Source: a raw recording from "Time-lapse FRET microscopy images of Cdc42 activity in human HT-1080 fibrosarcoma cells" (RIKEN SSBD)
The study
HT-1080 cells expressing Raichu-Cdc42 (11 recordings) or Raichu-Rac1 (8) were replated on collagen-coated glass for about 1 hour and filmed during spontaneous random migration, to relate local GTPase activity to edge protrusion and retraction.

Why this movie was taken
It is one of the eight Rac1 recordings, not chosen for any event. A live cell in 10% serum, with no stimulus or drug recorded, is imaged by widefield fluorescence (60x oil). Left, grey: CFP + FRET emission, the amount of membrane-targeted sensor, not activity. Right, same field and time: FRET/CFP ratio, reporting Rac1 activity, blue (1.76) to red (2.32); brightness follows sensor intensity and very dim areas are black. Each panel is 86 µm wide, 0.329 µm per pixel. There are 121 consecutive frames; the interval is uncertain (archive 10 min; about 1 min inferred more likely), so use frame numbers. Background was subtracted and channels smoothed; bleaching was not corrected, so slow whole-cell colour drift may be technical. Fine speckle is noise; ratios at dim edges or debris are unreliable.

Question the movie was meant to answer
How, if at all, does local Rac1 activity relate in space and time to movements of the cell edge?

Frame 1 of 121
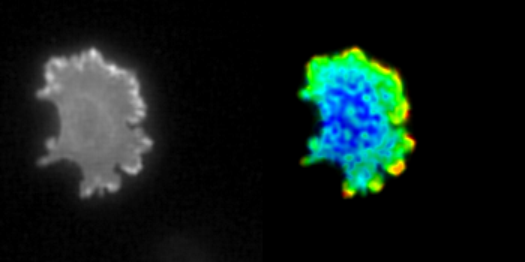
This HT-1080 fibrosarcoma cell, recently replated on collagen, has spread but has not settled on a single front. Rac1 is a membrane-bound switch, turned on by GEFs that load GTP and off by GAPs. From other work, active Rac1 recruits the WAVE complex, which drives Arp2/3 to build branched actin that pushes the membrane outward, while adhesions to collagen hold the gain and myosin pulls edges back. The Raichu probe carries its own Rac1 and so reports the local balance of GEF and GAP activity rather than endogenous Rac1 directly. The recording asks whether that balance rises before, with or after edge movement.

Rac1 activity is already polarised between periphery and centre: the ratio is low over the cell body and nucleus and highest along the broad scalloped margin and at the tips of several separate lobes. Sensor is also concentrated at this margin, probably in ruffled or folded membrane, but amount alone should largely cancel in the ratio. The smooth concave edges between lobes lack a comparable rim of activity, and their shape suggests tension between adhesions. Several lobes may therefore be competing as fronts. One frame cannot show which are advancing, and the highest values at the dim outermost rim are uncertain.

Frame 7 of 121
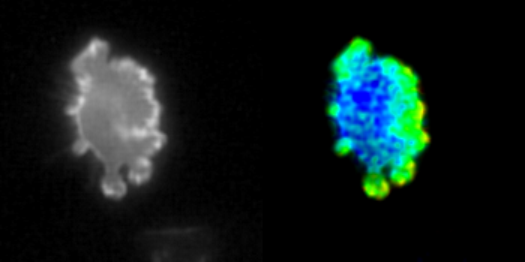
The cell is resolving its competing lobes into a front and a rear. The broad margin with high Rac1 activity creeps outward about 4–5 µm. On the opposite side the smooth edge draws in only about 3 µm, but its lobes withdraw roughly 10 µm: the lower protrusion is gone by frame 4 and the upper lobe goes over frames 5 to 7, leaving faint trailing strands, probably retraction fibres still stuck to collagen. The rear edge first straightens, which suggests adhesions releasing under actomyosin tension.

The order of events differs within this side. The broad base of the upper rear lobe loses Rac1 activity over frames 2 and 3 while its edge still holds, by more than the small dip across the whole cell body at frames 3 and 4. This hints that lost Rac1 activity can precede retraction. The narrow tip of the same lobe, however, stays active through frame 5 and dims only as it pulls in, and the lower protrusion also loses activity as it withdraws.

Activity alone does not predict advance: the lower end lobe rounds into a necked bulb, keeping a high ratio yet gaining only about 1 µm, while the upper end extends about 3 µm. The cleft between two front lobes closes into a sensor-rich seam, probably folded membrane, without a matching rise in Rac1 activity.

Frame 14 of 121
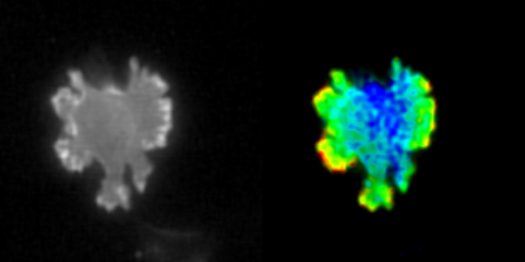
The front-rear axis I proposed at frame 7 does not hold: the former rear is protruding again, opposite the still-active broad margin, so the cell is being pulled between fronts.

Two small stubs on that side show increased Rac1 activity at frames 8 and 9 while still small, then grow into lobes extending about 5 µm by frame 14. This order fits local GEF activation driving branched actin, perhaps reinforced by new adhesion, though tiny stubs give uncertain ratios.

The upper end lobe shows the reverse. Its Rac1 activity falls from frame 8 and is very low by frames 12 and 13. Its tip slips back only about 3 µm by frame 12, then the lobe collapses roughly another 10 µm by frame 14, leaving faint strands. Losing Rac1 activity probably ends support for protrusion, while adhesions hold until tension pulls them free; late dimming makes the lowest ratios less certain. One lower bulb also loses activity and narrows, whereas its neighbour stays active, flares at its tip and extends about 4 µm.

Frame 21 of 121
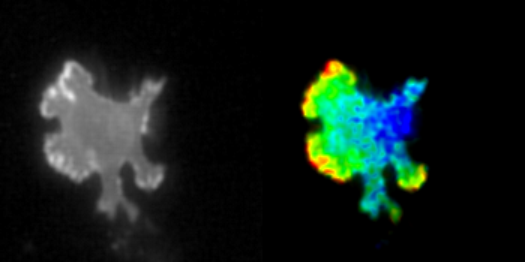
The cell resolves its tug-of-war by reversing: the lobes regrown at the former rear become the front, and the old broad margin becomes the rear. That margin's Rac1 activity falls over frames 16 to 18 while its edge recedes less than 1 µm and stays rich in sensor. It then collapses roughly 7–8 µm by frame 21, leaving a low-activity, sensor-bright rim, probably folded membrane. Loss of Rac1 activity therefore precedes retraction here. Actomyosin tension probably peels off adhesions no longer renewed by protrusion. Activity stays high on the opposite side meanwhile, so uniform colour drift cannot explain the change.

There, a small upper projection merges with its neighbouring lobe, and this front advances about 4 µm with a highly active rim. Competition for limited membrane or Rac1 regulators might link the two sides.

The lower bulbs swap roles. The narrowed one regains an active patch by frame 16, then swells; its neighbour loses activity, thins and forks, yet does not retract, so low Rac1 activity does not force immediate withdrawal.

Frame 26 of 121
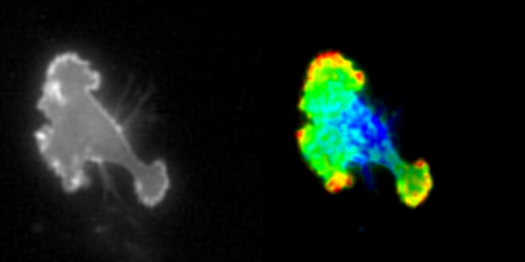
The cell is consolidating its new front by eliminating arms whose Rac1 activity is low. The upper rear arm thins at frame 22, then collapses about 15 µm by frame 23. The forked lower arm, which I noted had not retracted, withdraws over frames 23 and 24, so its earlier loss of activity preceded retraction by several frames. Both leave strands, probably retraction fibres, and sensor-bright spots at their bases, probably gathered membrane. Delayed, abrupt failure fits adhesions yielding to actomyosin tension once protrusion no longer renews them. The rear edge pulled straight between the survivors also suggests tension.

The surviving structures keep active rims, although the lower flank of the front is already weakening by frame 26. The upper front lobe extends about 3 µm and broadens, while the cleft between the front lobes narrows. The remaining bulb lengthens about 5 µm on a narrow neck, resisting full polarisation. It is well above the cell body in Rac1 activity throughout, and rises only slightly further at frames 24 and 25 after most of the lengthening, so steady activity probably sustains this protrusion and no leader can be picked out.

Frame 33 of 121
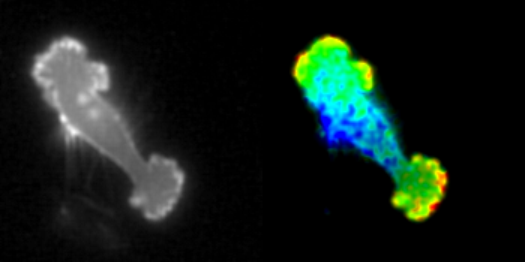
The cell turns its axis and becomes bipolar, with two active lamellae pulling away from each other along a narrowing body. The broad front I called consolidated at frame 26 did not last. Its lower flank loses Rac1 activity by frame 28 while the edge still holds, then withdraws by frame 31, again putting the loss before retraction.

The lower lobe follows a different order. Its tip stays active and creeps forward about 2 µm while its base thins into a neck, so local Rac1 activity cannot save an arm whose base is giving way. The tip loses activity by frame 31, but stays anchored until the arm collapses about 15 µm by frame 33, leaving strands and a sensor-rich, low-activity edge. The lowest activity has thus moved from the old rear to this newly retracting flank.

The two survivors each gain about 5 µm and broaden behind active rims. Membrane and cytoplasm freed from the lost arm may feed them, and tension between them probably straightens the body.

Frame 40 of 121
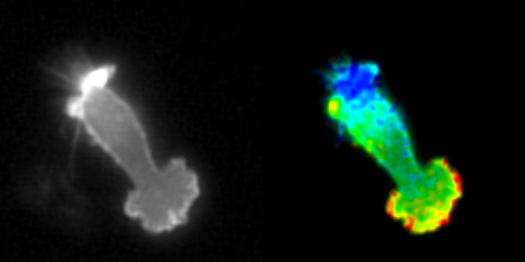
The cell settles its two-ended pull: the upper lamella fails and becomes the rear, while the opposite lamella becomes the single broad front. Rac1 activity drops across most of the upper lamella between frames 35 and 37, as its outer flank starts to draw in. The tip holds until about frame 38, then collapses roughly 8 µm between frames 39 and 40, leaving a fan of probable retraction fibres and a sensor-rich, low-activity knot, probably gathered membrane. The small side lobe stays active through frame 38, loses activity at frame 39 and is swept inward next, so a local Rac1 patch did not rescue this end.

The surviving front widens and advances 4–5 µm behind a persistently active rim, mostly before the collapse, so freed membrane cannot be its main driver. Activity also rises in the adjoining body, which opposes the loss at the rear. A new active bulb beside the rear knot may be a bleb or renewed protrusion; one frame during rapid movement cannot decide.

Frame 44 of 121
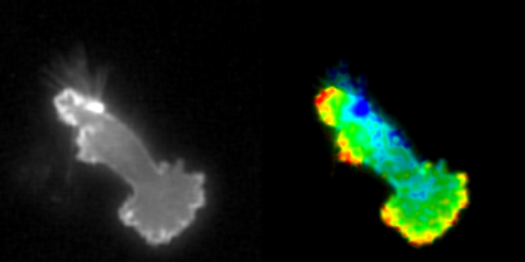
The cell does not settle on the single front I proposed at frame 40: its retracting end repolarises sideways while the opposite front keeps advancing. The questionable bulb now looks like renewed protrusion, although it may have begun as a bleb. Its Rac1 activity jumps at frame 41 with little extension, then it pushes out about 4–5 µm as a ruffled, persistently active lobe.

The neighbouring flank behaves similarly, though not as a clean order. A band of activity strengthens along its nearly smooth edge at frames 40 and 41, but the edge is already shifting outward by 1–2 µm. A small bulge appears at frame 42 and a lobe spreads over frames 43 and 44, as activity climbs further. Local GEF activation driving branched actin would fit, with activity and protrusion building together.

Meanwhile the low-activity knot withdraws about 9 µm, mostly by frame 42, and compacts within micrometres of the active lobe. Such close opposites imply local control. Tension released by the collapse might favour new protrusion, but this is a guess. The old front gains another 2–4 µm, so new activity here has not yet cost it its lead.

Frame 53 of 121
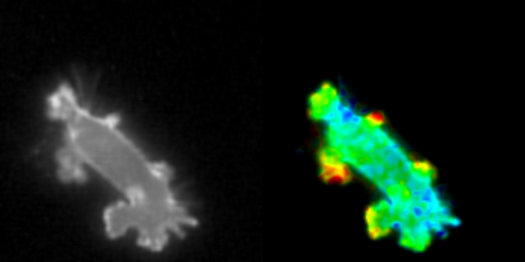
The cell loses its broad front and redistributes Rac1 activity into several competing lobes. The front's rim flares at frame 45, then weakens by frame 47 while its outer side still gains about 2 µm. By frame 49 the margin has split into low-activity fingers, and the outer side draws back about 5 µm between frames 50 and 53, leaving thin strands. Loss again precedes net retraction, so the lead I noted at frame 44 was temporary; the flare did not secure it. GEF activity probably became patchy, leaving some adhesions to resist contraction alone.

The front's opposite corner remains active and extends about 5 µm as a necked lobe. The ruffled side lobe also extends, although its dim outer edge makes its peak ratio uncertain.

Two buds emerge from the previously inactive flank. Activity appears with the first by frame 49, while the second becomes most active only after projecting, so feedback may amplify protrusion. The sensor-rich knot disperses, perhaps unfolding stored membrane.

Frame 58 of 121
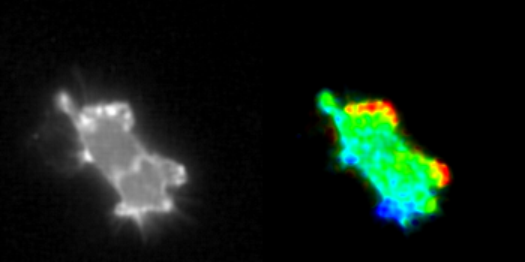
The cell reorganises its polarity sideways: the two flank buds become fronts, while the old front and the ruffled side lobe opposite fail. The upper bud spreads along the flank into a lobe roughly 15 µm wide and advances about 5 µm, and the second extends a similar distance. Both keep highly active rims throughout, as expected if sustained GEF activity feeds branched actin and new adhesions.

Loss again precedes collapse. The old front's necked corner, still extending at frame 53, weakens by frame 55 and has low activity by frame 56. Its margin creeps back, then collapses about 8 µm at frame 58 into a sensor-bright, low-activity edge. The side lobe weakens at frame 56 with its edge nearly in place and is mostly gone by frame 58, a shorter lag that suggests weaker adhesion.

The upper end lobe thins to a knobbed stalk but stays anchored. A band of higher activity crosses the body from the second bud around frame 55, possibly a dorsal ruffle. Competition or released tension could link gains and losses, but both fronts were already growing before the main collapse.

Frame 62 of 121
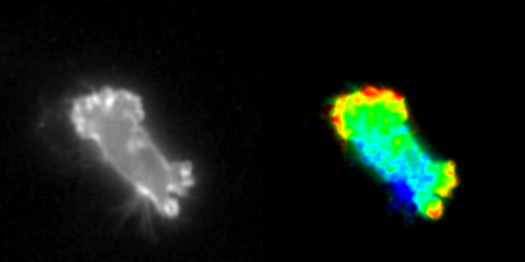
The cell consolidates a long front-rear axis, with the upper bud widening into a capping lamella and a low-activity rear at the opposite end. The front advances about 5 µm by frame 62 and broadens to roughly 23 µm behind a continuously active rim. The thinned stalk beside it, still anchored at frame 58, collapses by frame 59, gathering sensor-rich membrane at its base. Unlike earlier collapse sites, this corner gains Rac1 activity at once, strongly by frame 60. Activity therefore probably spread sideways from the adjoining lamella, through GEF feedback or released tension, so retraction does not impose lasting inactivity.

The old front's low-activity corner withdraws several micrometres further, mostly by frame 59, then holds, pinned beside probable retraction fibres, as its activity falls further. The adjoining body also loses activity, while rims stay high, arguing against uniform drift.

Polarity remains incomplete: the second bud advances slightly and frays into fingers as its peak activity eases. The rear corner beside it brightens at frame 61, then rounds into an active bulb by frame 62, possibly bleb-like.

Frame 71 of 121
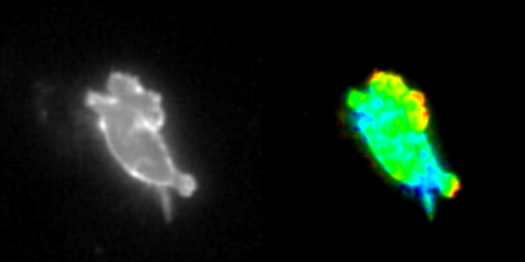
The cell turns its front by losing one shoulder of the capping lamella and extending the other. The shoulder beside the collapsed stalk stays active and spreads about 2 µm by frame 65, but most of its Rac1 activity fades by frame 67, before most of the withdrawal. It frays into spikes, then pulls in roughly 9 µm by frame 71, leaving a low-activity flank and a knob. The opposite shoulder keeps the most active rim and advances steadily, about 7 µm in all. Its growth predates the collapse, so released tension cannot have started it. By frame 71 this front has divided into two lobes with weaker peaks.

At the rear, the bulb loses activity and thins into an anchored, tapering tether, probably drawn out by contraction. The second bud's tip stays highly active yet gains no ground, perhaps because adhesion or tension cancels protrusion. The adjoining rear margin rounds and regains moderate activity, so low Rac1 activity does not permanently mark a rear.

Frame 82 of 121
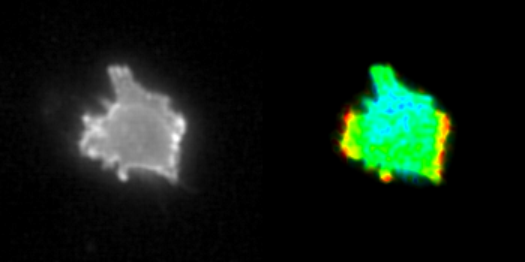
The cell abandons its long axis and pulls sideways between two active flanks. The inactive flank beside the collapsed stalk recovers first: Rac1 activity rises along its nearly smooth edge at frame 72, before clear advance. The edge then ruffles and spreads by up to about 7 µm by frame 82, less at its ends. This order fits local GEF activation driving branched actin, and shows again that retraction leaves no lasting block.

The second bud keeps a highly active tip through frame 78 with only about 2 µm of gain. Its activity fades as it thins at frame 80, and by frame 82 it has collapsed about 9 µm, leaving a faint strand. The hollow flank beside it starts to fill and gain activity by frame 80, before the collapse is complete, so released membrane or tension could assist but probably did not start it.

The old front narrows to a stalk by frame 80 as its base loses activity, too closely timed to order. Its tip holds, probably by adhesion, although its activity has faded by frame 82.

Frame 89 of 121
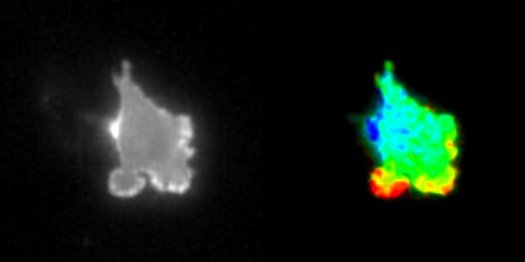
The cell drops one of its two active flanks and swings its front toward the margin opposite the thinning stalk. A tiny bulb there is already highly active at frame 82, then swells into a lobe about 12 µm wide that extends roughly 5 µm. The adjacent corner gains activity at frames 83 and 84 as it broadens, then advances about 4–5 µm. This fits GEF-driven branched actin, though the rounded bulb may have begun as a bleb, and its earliest ratio is uncertain.

Across the cell, most of the failing flank loses activity at frames 84 and 85 while fraying and drawing in, so loss and retraction overlap. One active knob persists, but its base becomes inactive and its own activity falls by frame 87; it collapses by frame 89, leaving a strand and a sensor-rich, low-activity knot. The new lobes were growing before that final collapse, although earlier withdrawal could have helped them.

The surviving flank gains only about 2 µm, becoming notched as its activity eases. The low-activity stalk thins to a spike without its tip retracting, presumably held by adhesion.

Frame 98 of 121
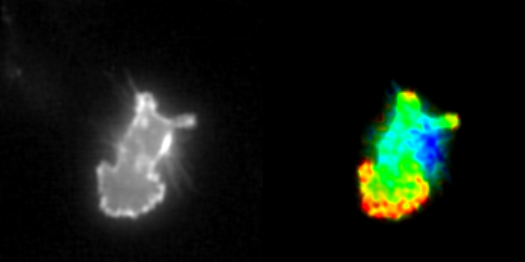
The cell narrows its front to a single lobe, as the corner I had grouped with it at frame 89 fails. The surviving lobe broadens from about 12 to 22 µm and advances roughly 7 µm behind a continuously active rim, consistent with sustained GEF activity and branched actin. The adjoining corner loses Rac1 activity at frame 93 and reaches very low values by frame 95, while its edge frays but largely holds. By frame 97 it has collapsed roughly 10 µm, leaving probable retraction fibres and a sensor-rich, low-activity edge. Loss again precedes the main withdrawal.

The thin stalk loses its remaining activity by frame 91 and snaps back about 15 µm by frame 92. Its new corner gains modest activity at frame 93, then extends about 4 µm as a more active bulb by frame 95, so activation may lead renewed protrusion, though blebbing is possible. The side arm forms differently: its active tip stays put while the flank around it withdraws, so activity there marks an anchored tip rather than an advancing one.

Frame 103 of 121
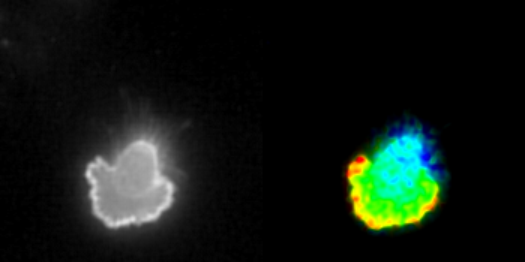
The cell polarises fully, clearing its last rear arms so that one broad Rac1-active lamella caps a compact, low-activity body. The rear bulb I saw gaining activity at frame 95 proves transient: its Rac1 activity fades over frames 99 to 101 while its tip recedes only about 2 µm, then the end collapses roughly 13 µm by frame 103. The side arm's anchored tip follows the same order on a shorter clock, turning inactive at frame 102 while still in place and gone a frame later. The fan of probable retraction fibres suggests actomyosin pulled off adhesions that protrusion no longer renewed.

The front advances about 3 µm and broadens from 22 to roughly 28 µm, partly before the collapse, so released membrane or tension did not start it. The rounded body, probably holding the nucleus, is drawn in behind it. Activity meanwhile eases inside the lamella and narrows toward the rim, though the edge does not retreat, so a thin active rim can accompany continued spreading.

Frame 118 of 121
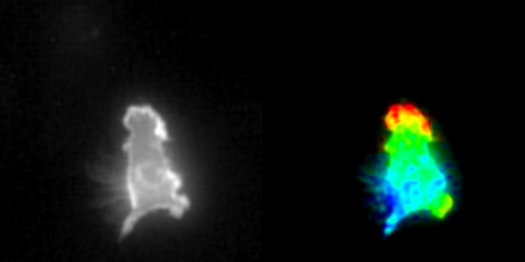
The cell reverses its polarity: a new front grows from the rear while the broad lamella breaks up, so the full polarisation I described at frame 103 was temporary. The rear apex sharpens and gains slight Rac1 activity by frame 105, before clear extension. It becomes an active bulb by frame 108, then advances about 10 µm in all and broadens into the most active cap by frame 118. This fits local GEF activation feeding branched actin, possibly along adhesive remnants left by the previous retraction.

The old lamella's side lobe stays highly active and bulges another 3–4 µm until frame 108. That flank then loses activity by frame 111 while its edge largely holds through frame 113. It collapses roughly 8–10 µm by frame 115, leaving probable retraction fibres, so loss again precedes withdrawal. The new front was already growing, so this collapse did not start it.

The old lamella's remnants are a moderately active corner and a tail whose tip loses activity by frame 118 but stays nearly in place, probably anchored under tension.

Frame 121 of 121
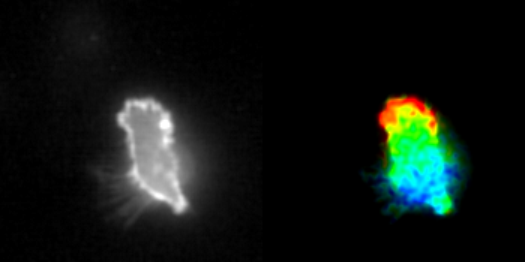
The cell completes its reversal by pulling off the old lamella's tail, leaving one Rac1-active front and a low-activity rear that tapers to the remaining corner. The tail's tip falls to still lower activity at frame 119 while receding only about 2 µm, then collapses roughly 15 µm by frame 120. The fan of probable retraction fibres and the straight, sensor-rich, low-activity edge left behind fit actomyosin tension breaking adhesions that protrusion no longer renewed.

The front gains about 2 µm and widens from about 14 to 18 µm behind a continuously active rim, extending growth that began before this collapse. The surviving corner stays in place as its activity eases, so it now looks more like an anchored rear than a rival front.

Across the recording, loss of Rac1 activity often precedes retraction, with adhesion probably setting the delay. Gains precede some protrusions but follow others, and active tips can stall. This correlation cannot establish cause, and earlier reversals suggest this polarity may also be temporary.

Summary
Rac1 is a membrane switch set locally by GEFs and GAPs. In other work, active Rac1 drives branched actin through WAVE and Arp2/3, while adhesions hold the edge and myosin pulls it back. This cell never kept one front. It began with active lobes around a low-activity centre (frame 1), reversed its axis by frame 21, and became a bipolar cell pulling against itself by frame 33. One broad front won around frame 40 but failed by frame 53. Flank buds then became fronts (frame 58), and a capping lamella formed by frame 62. It lost a shoulder by frame 71, and activity shifted between flanks through frames 82 and 89. One lamella capped a compact body by frame 103, then broke up as the former rear became the new front (frames 105–121). Retraction slightly outpaced protrusion: the footprint shrank by roughly 30% while total sensor signal fell only about 8%, so the cell grew more compact. Throughout, low-activity arms stayed anchored and then collapsed, leaving probable retraction fibres. Adhesion and contraction probably decide when an edge gives way, while Rac1 marks edges able to keep protruding.

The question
The movie answers this partly. In space, sustained advance usually occurred behind a highly active rim (frames 58, 98, 121), and collapsed edges were usually low in activity. In time, loss of activity often preceded the main collapse, by one to several frames (16–21, 28–31, 55–58, 93–97, 111–115). Gains preceded some protrusions (72–82, 105–108) but followed or accompanied others (40–44, 49–53). Taken over the whole edge, however, local activity matched the movement just completed better than the movement about to come (correlation 0.62 against 0.53), and it matched movement three frames earlier (0.56) better than two frames later (0.33). Three other Rac1 cells showed the same lean. So activity mostly accompanies or trails edge speed. Its loss ahead of a collapse may follow an earlier slowing of protrusion rather than trigger retraction. Exceptions matter: active tips stalled (62–71, 73–78), as in fibroblasts whose Rac1 stayed on during stalling and switched off at the edge on retraction [PMC4766498]. Low-activity tips stayed anchored, and some loss overlapped retraction (3–6, 84–85). The uncertain frame interval prevents real lag times, dim edges weaken early ratios, and unperturbed cells cannot show cause.

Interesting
1. Former rears become fronts. Retracted edges regained activity and protruded (frames 8–14, 59–60, 72–82, 105–118). Retraction therefore leaves no lasting block, and adhesive remnants or released tension may even favour return. The recurrence is clear, but the mechanism is a guess. Test whether new fronts follow old tracks more than chance, using adhesion markers and uniform versus patterned collagen.

2. The delay between Rac1 loss and collapse varies, from about one frame in the side arm (102–103) to three or four in the old lamella's flank (111–115). Adhesion strength may set this timer. I am fairly confident the delays vary, but not why. Image paxillin and myosin with the sensor, and vary collagen density or inhibit ROCK.

3. Collapsing arms leave sensor-rich, low-activity knots (40, 89), and one later disperses (by 53). They may store folded membrane for new protrusions, though thickness or sensor clustering could brighten them. I am moderately confident about folding and unsure about reuse. Test with a neutral membrane marker, photoactivation and electron microscopy.

